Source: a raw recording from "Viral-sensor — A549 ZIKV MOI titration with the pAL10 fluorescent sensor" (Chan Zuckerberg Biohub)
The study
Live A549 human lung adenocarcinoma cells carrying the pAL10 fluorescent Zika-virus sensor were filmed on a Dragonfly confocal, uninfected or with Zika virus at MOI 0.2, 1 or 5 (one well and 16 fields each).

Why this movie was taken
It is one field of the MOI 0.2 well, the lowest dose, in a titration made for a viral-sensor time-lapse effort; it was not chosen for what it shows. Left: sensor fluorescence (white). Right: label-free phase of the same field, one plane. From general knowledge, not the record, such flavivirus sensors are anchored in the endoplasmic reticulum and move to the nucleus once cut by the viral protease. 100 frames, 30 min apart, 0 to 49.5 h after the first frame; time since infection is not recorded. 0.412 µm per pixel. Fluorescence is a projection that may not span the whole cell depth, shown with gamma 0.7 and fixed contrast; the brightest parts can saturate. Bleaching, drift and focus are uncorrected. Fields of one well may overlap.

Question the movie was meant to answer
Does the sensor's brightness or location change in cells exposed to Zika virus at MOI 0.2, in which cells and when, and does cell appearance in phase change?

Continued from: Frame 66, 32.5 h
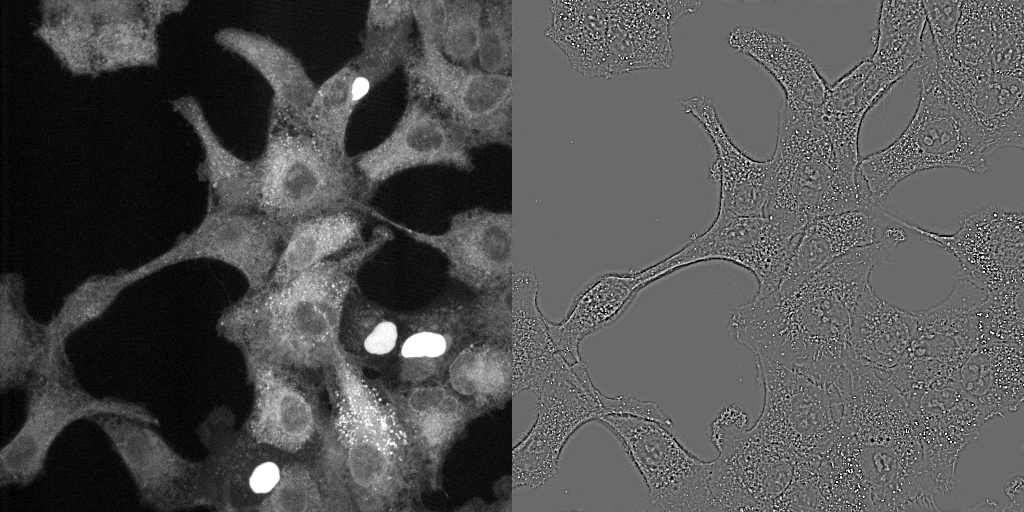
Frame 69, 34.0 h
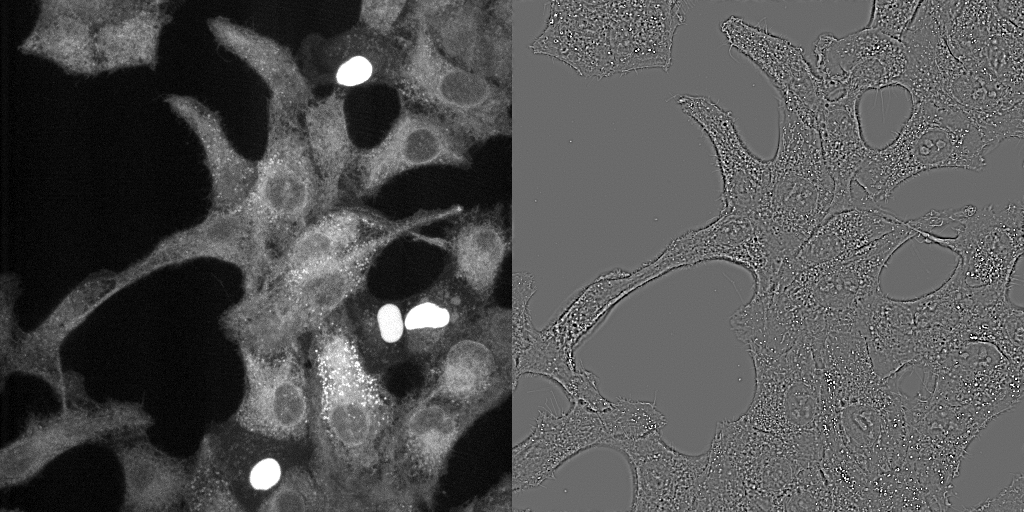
The upper spindle responder's nucleus recovers, which settles 32.5 h in favour of reversible squeezing over death. It is still compact at 33 h, a larger oval by 33.5 h and broad by 34 h, as the cell frees itself from its neighbours and spreads a thin, ruffled sheet. Cut sensor stays concentrated throughout, so the envelope held.

In the brighter daughter of the ring responder, the nucleus flattens against a rounded, moderately sensor-positive perinuclear body, clearest from 33 h, and is slightly concave there by 34 h. This partly revives the replication-compartment idea, though the parent's notch relaxed and this one may too. The dimmer daughter's nucleus narrows to an upright capsule.

No new cell converts. The puncta-rich cell retracts its upper arm and packs puncta beside a rimmed, unfilled nucleus. The lower ring cell, its nucleus also unfilled, elongates its arm. The right-hand neighbour rounds up at 33 h on a fan of retraction fibres, is a small round body at 33.5 h and respreads by 34 h with a smaller, rimmed nucleus. It probably divided, with its sister beyond the field edge; its nucleus stays unfilled either way.

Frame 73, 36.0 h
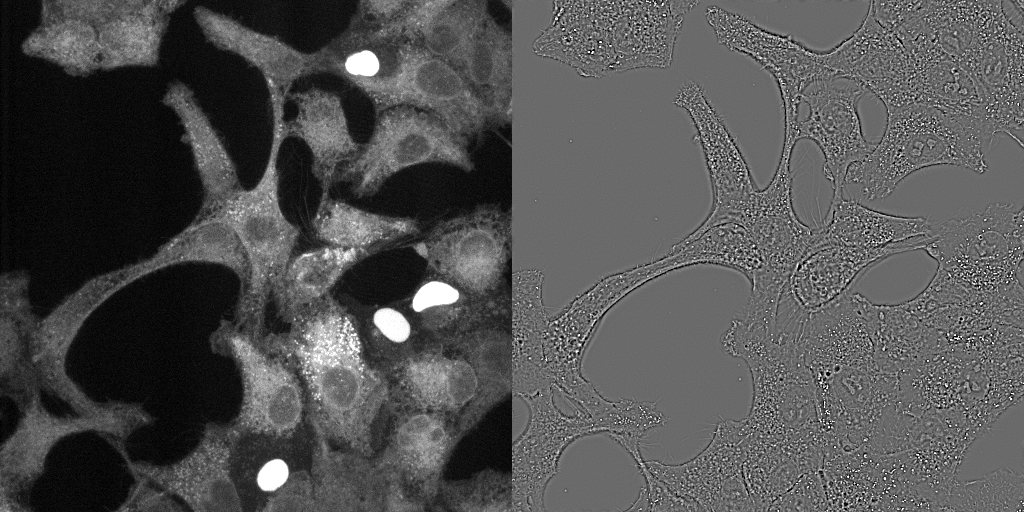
The lower ring cell abruptly gives up its spread shape, probably to enter mitosis. It keeps a rimmed, unfilled nucleus through 35.5 h. By 36 h it has pulled in both its long arm and its opposite lamella and become a compact body with a sharp edge in phase, puncta packed along one side and patchy dark areas inside, which may be chromosomes excluding ER. Early death or a simple recoil could look similar in one frame, and nothing here suggests sensor release.

Beside it, the brighter daughter's nucleus stays curved around the same rounded, moderately sensor-positive body throughout. With its onset near 33 h, this has lasted about three hours while the cell kept moving, which strengthens the case for an ER-derived replication compartment, though marker-free images cannot prove it. Its dimmer sister merely tilts.

Tension reopens the sheet above: a gap appears by 35 h and widens, leaving fine retraction fibres, as one cell thins into a strand and the small cell pulls free. No new cell converts, including the puncta-rich one.

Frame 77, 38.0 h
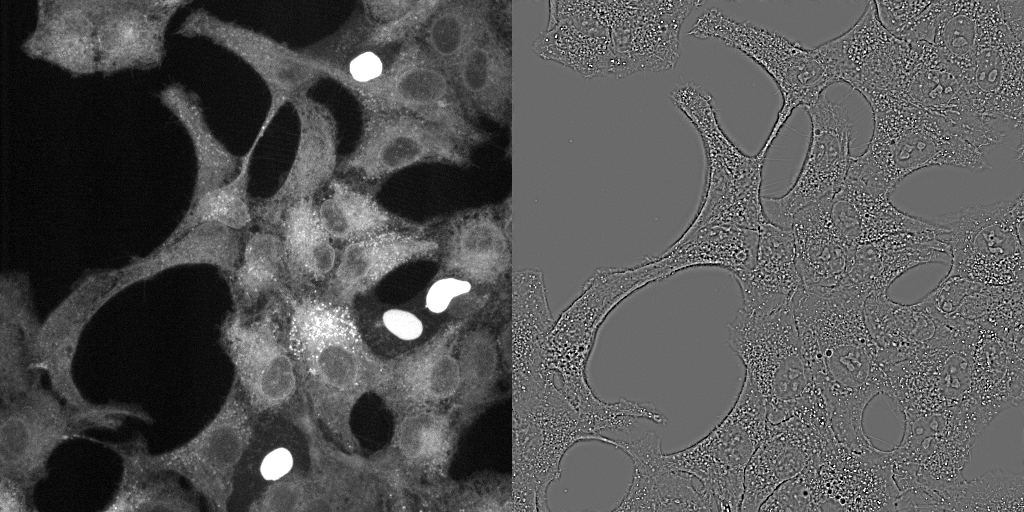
The lower ring cell divides, which confirms the suspected mitosis at 36 h. Two rounded bodies replace it by 36.5 h, spread from 37 h, and by 38 h each has a nucleus darker than its cytoplasm. This is a useful contrast to the ring responder, whose daughters quickly concentrated cut sensor in their rebuilt nuclei: mitosis alone does not drive sensor into the nucleus, so this mother probably carried little or no cut sensor.

The puncta-bearing cell beside it, attached to the left-hand bridge, also contracts at 36.5 h with patchy dark spaces inside. Two rounded bodies appear by 37 h and respread, so it probably divided too. As these cells spread, they reseal much of the gap, while a thin strand still reaches the upper cell.

No new cell converts, and all four responder nuclei stay filled. The brighter daughter's nucleus curves more deeply around the rounded body from 37 h, now about five hours after onset. That still fits a replication compartment, although a closely pressed, overlapping neighbour's nucleus could look similar.

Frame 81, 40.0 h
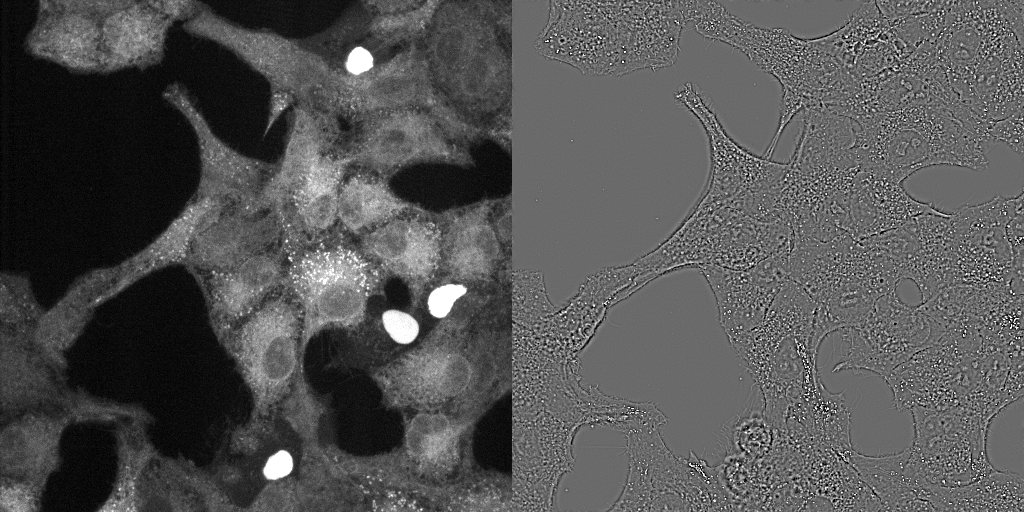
Tension reshapes the sheet while protease activity stays in the four responder nuclei. The puncta-rich cell pulls its lower margin toward its nucleus from 39 h, leaving retraction fibres as the adjoining gap widens. Its nucleus contrasts less with the cytoplasm by 40 h but does not rise above it, so this probably reflects thickening rather than cleavage. The strand to the upper cell breaks by about 39.5 h and recoils to a spike.

Beside the bottom responder, a cell with an unfilled nucleus contracts by 39.5 h. Two round, refractile bodies lie there at 40 h, probably new daughters, though rounding before death remains possible. Neither concentrates sensor yet.

The brighter ring daughter's nucleus changes from kidney-shaped to a tapered teardrop by 40 h, so its indentation is less fixed than I suggested. In phase, coarse, vacuole-like texture develops around the upper spindle responder's compact nucleus from 39 h. Overlapping neighbours make its source hard to see here, but its sister, less overlapped in the adjoining field, already holds a rounded, coarse granular mass beside its bright nucleus at 37.5–40 h. That supports vacuolation or membrane build-up within the responders themselves.

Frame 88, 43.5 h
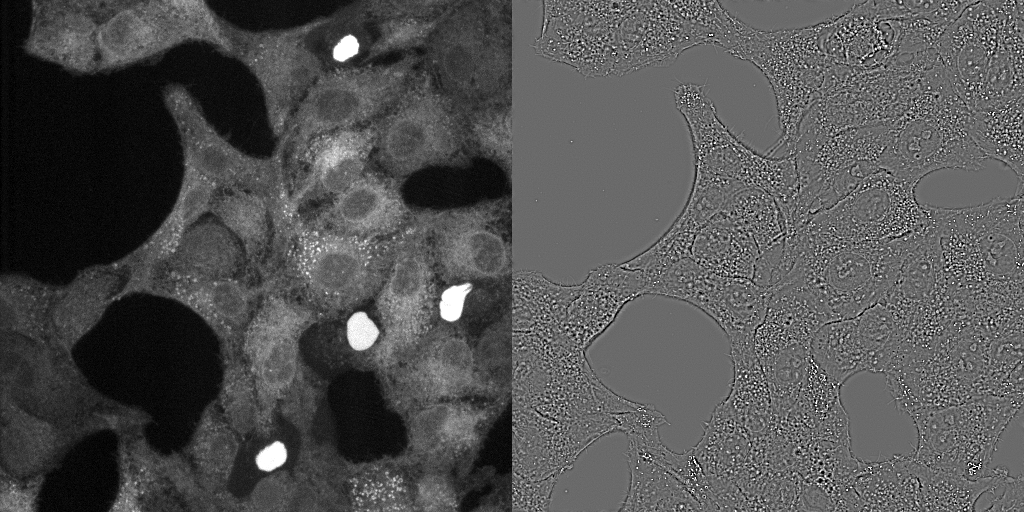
The responder nuclei that began filling about a day ago now look more distorted, and no further cell convincingly converts. The brighter ring daughter's nucleus curves into a crescent by 41 h, is ragged at one end by 42 h and carries a finger-like projection at 43.5 h. Compression by membrane or neighbours is likely, early degeneration possible. Its signal stays concentrated, so no major envelope rupture is evident. The bottom responder's nucleus, in contrast, stays a compact oval. In phase, the coarse texture around the upper spindle responder persists as its nucleus shrinks and the cell sharpens into angular outlines, strengthening the case for vacuolation there. No responder dies in this field, but its sister in the adjoining field condenses to a small bright ball at 41 h and loses its signal by 41.5 h, probably by dying.

One daughter of the lower ring cell has a nucleus slightly above its surroundings by 43.5 h; onset of cleavage is possible but too faint to call.

The dimmer ring daughter still crawls, spreading sensor-poor cytoplasm across part of the neighbouring gap. The puncta-rich cell's nucleus again looks darker than its cytoplasm by 42 h, supporting thickening rather than cleavage earlier. The refractile bodies flatten by 40.5 h without filling their nuclei, supporting division. The left-hand gap's border smooths into an arc, probably through actomyosin tension, as the spike above withdraws.

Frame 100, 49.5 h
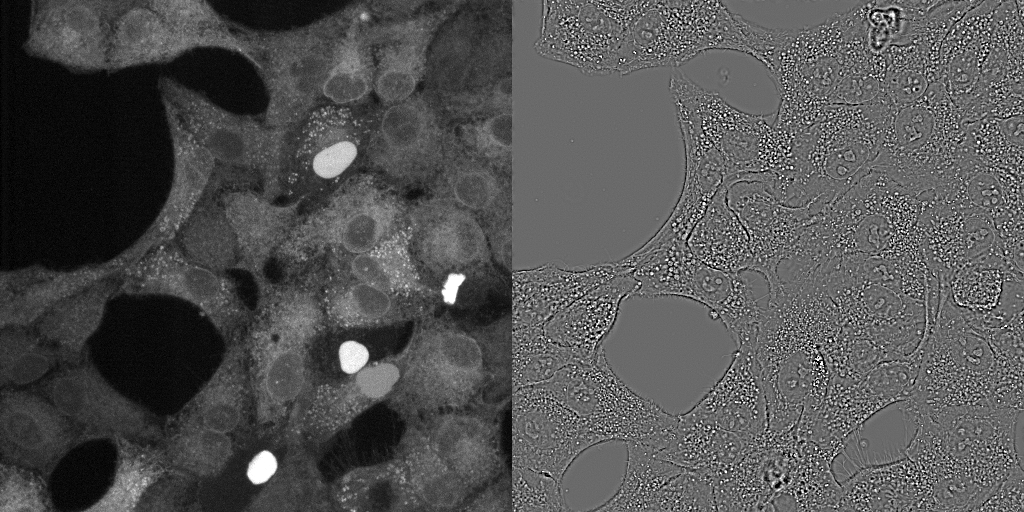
Two sister cells release sensor into their nuclei, the first new conversions for about a day, while an older responder probably dies. Both are daughters of the lower ring cell, which divided at 36.5 h. The upper one's nucleus clearly exceeds its cytoplasm by about 45 h and brightens to 49.5 h as the cytoplasm dims; its sister, pressed against the dimmer ring daughter, follows from about 47 h. Their shared origin could mean an infection already present but undetected in the mother. A second round from the adjacent responders also fits, as does slow infection from the medium.

The upper spindle responder's nucleus shrinks, then its signal vanishes between 45.5 and 46 h without reaching the field edge. Its coarse body breaks into refractile clumps, so membrane failure probably let soluble sensor escape. The brighter ring daughter's nucleus bends around a rounded granular body that sharpens in phase from 46.5 h, and its area roughly halves to about 65 µm² by 49.5 h. Zika also induces cytoplasmic vacuoles in dying neural progenitors (PMC7697661).

The bottom responder's nucleus changes little. The clumps near it follow an unconverted neighbour, which balls up and blebs at 45 h, so that cell probably died instead.

Other cells still divide: one just below the spindle responder rounds at 44 h, and two daughters respread by 45.5 h. The puncta-rich cell contracts at 45 h, and two cells occupy its place by 46.5 h.

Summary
These A549 cells hold pAL10 uncut, presumably on ER membranes, until Zika protease frees its fluorescent part to enter the nucleus. At the start the sensor fills the cytoplasm and leaves most nuclei dark. The ring cell converts first, probably from 12.5–13 h and clearly by 14.5–17 h. Two spindle cells, daughters of the star-shaped cell that rounded at 11 h, follow together by 17–20 h, and the bottom cell by 19–22 h. In each, the nucleus brightens over hours while the cytoplasm dims. The converted cells keep crawling, and the ring responder divides at 27–28 h, passing cut sensor to both daughters. Unconverted neighbours divide repeatedly, and the sparse cells become a gapped sheet. One spindle sister leaves the field; the adjoining field shows it condense and lose its signal at 41–41.5 h. The other develops coarse, vacuole-like texture from about 39 h and loses its signal at 45.5–46 h, so both probably die. The two daughters of the lower ring cell convert from about 44–47 h. By 49.5 h a rounded granular body fills much of the brighter ring daughter beside its shrunken nucleus.

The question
This movie answers it partly. Sensor location and brightness clearly change in a minority of cells: the frames at 22.0 and 28.5 h show nuclei far brighter than their depleted cytoplasm, beside unconverted neighbours. Six cells convert, four between about 13 and 22 h and two after about 44 h, but they belong to only four lineages because four of the six are sister pairs; the ring responder's second bright nucleus comes from division. Phase changes come late: responders look ordinary at 22.0 h, whereas texture, nuclear shrinkage and signal loss follow about a day after conversion. No nucleus filled in sampled frames of two uninfected fields over the same 49.5 h, whereas an MOI 1 field had about ten filled nuclei by 20 h, which supports a viral cause. The movie still lacks a viral marker and the infection time, so no single conversion can be firmly assigned to Zika, nor its delay measured. Saturated nuclei prevent exact measurement.

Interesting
Mitosis redistributes cut sensor. The ring responder's signal mixes through the cell at 27 h and refills both daughter nuclei by 28.5 h, faster than the first conversion. Protease activity therefore did not block division, and counting bright nuclei can overcount infections. I am confident of the division; lineage tracking with a histone marker and viral RNA staining would test how infection is inherited.

Conversions run in families. The spindle sisters convert almost in step about 5–6 h after birth, and the lower ring cell's daughters about 8–10 h after theirs, roughly 2–3 h apart. Infection carried silently through division would explain this, as would shared exposure of neighbouring sisters; two pairs cannot decide. The later pair also lies beside earlier responders, so local spread remains plausible, although many touching neighbours stay unconverted. Neutralising antibody added after the first conversions, with lineage tracing across fields, would separate inheritance from spread.

A rounded perinuclear body indents the brighter ring daughter's nucleus from 33 h; the shape changes repeatedly, and by 46.5–49.5 h the nucleus is a shrunken bent remnant beside a granular mass, much as in the spindle sister before it lost its signal. Enlarged replication compartments or ER-derived vacuoles are the likeliest explanations, and a neighbour's pressure looks less likely late on. My confidence is moderate; double-stranded RNA, NS3 and lamin staining, with electron microscopy, would separate these.

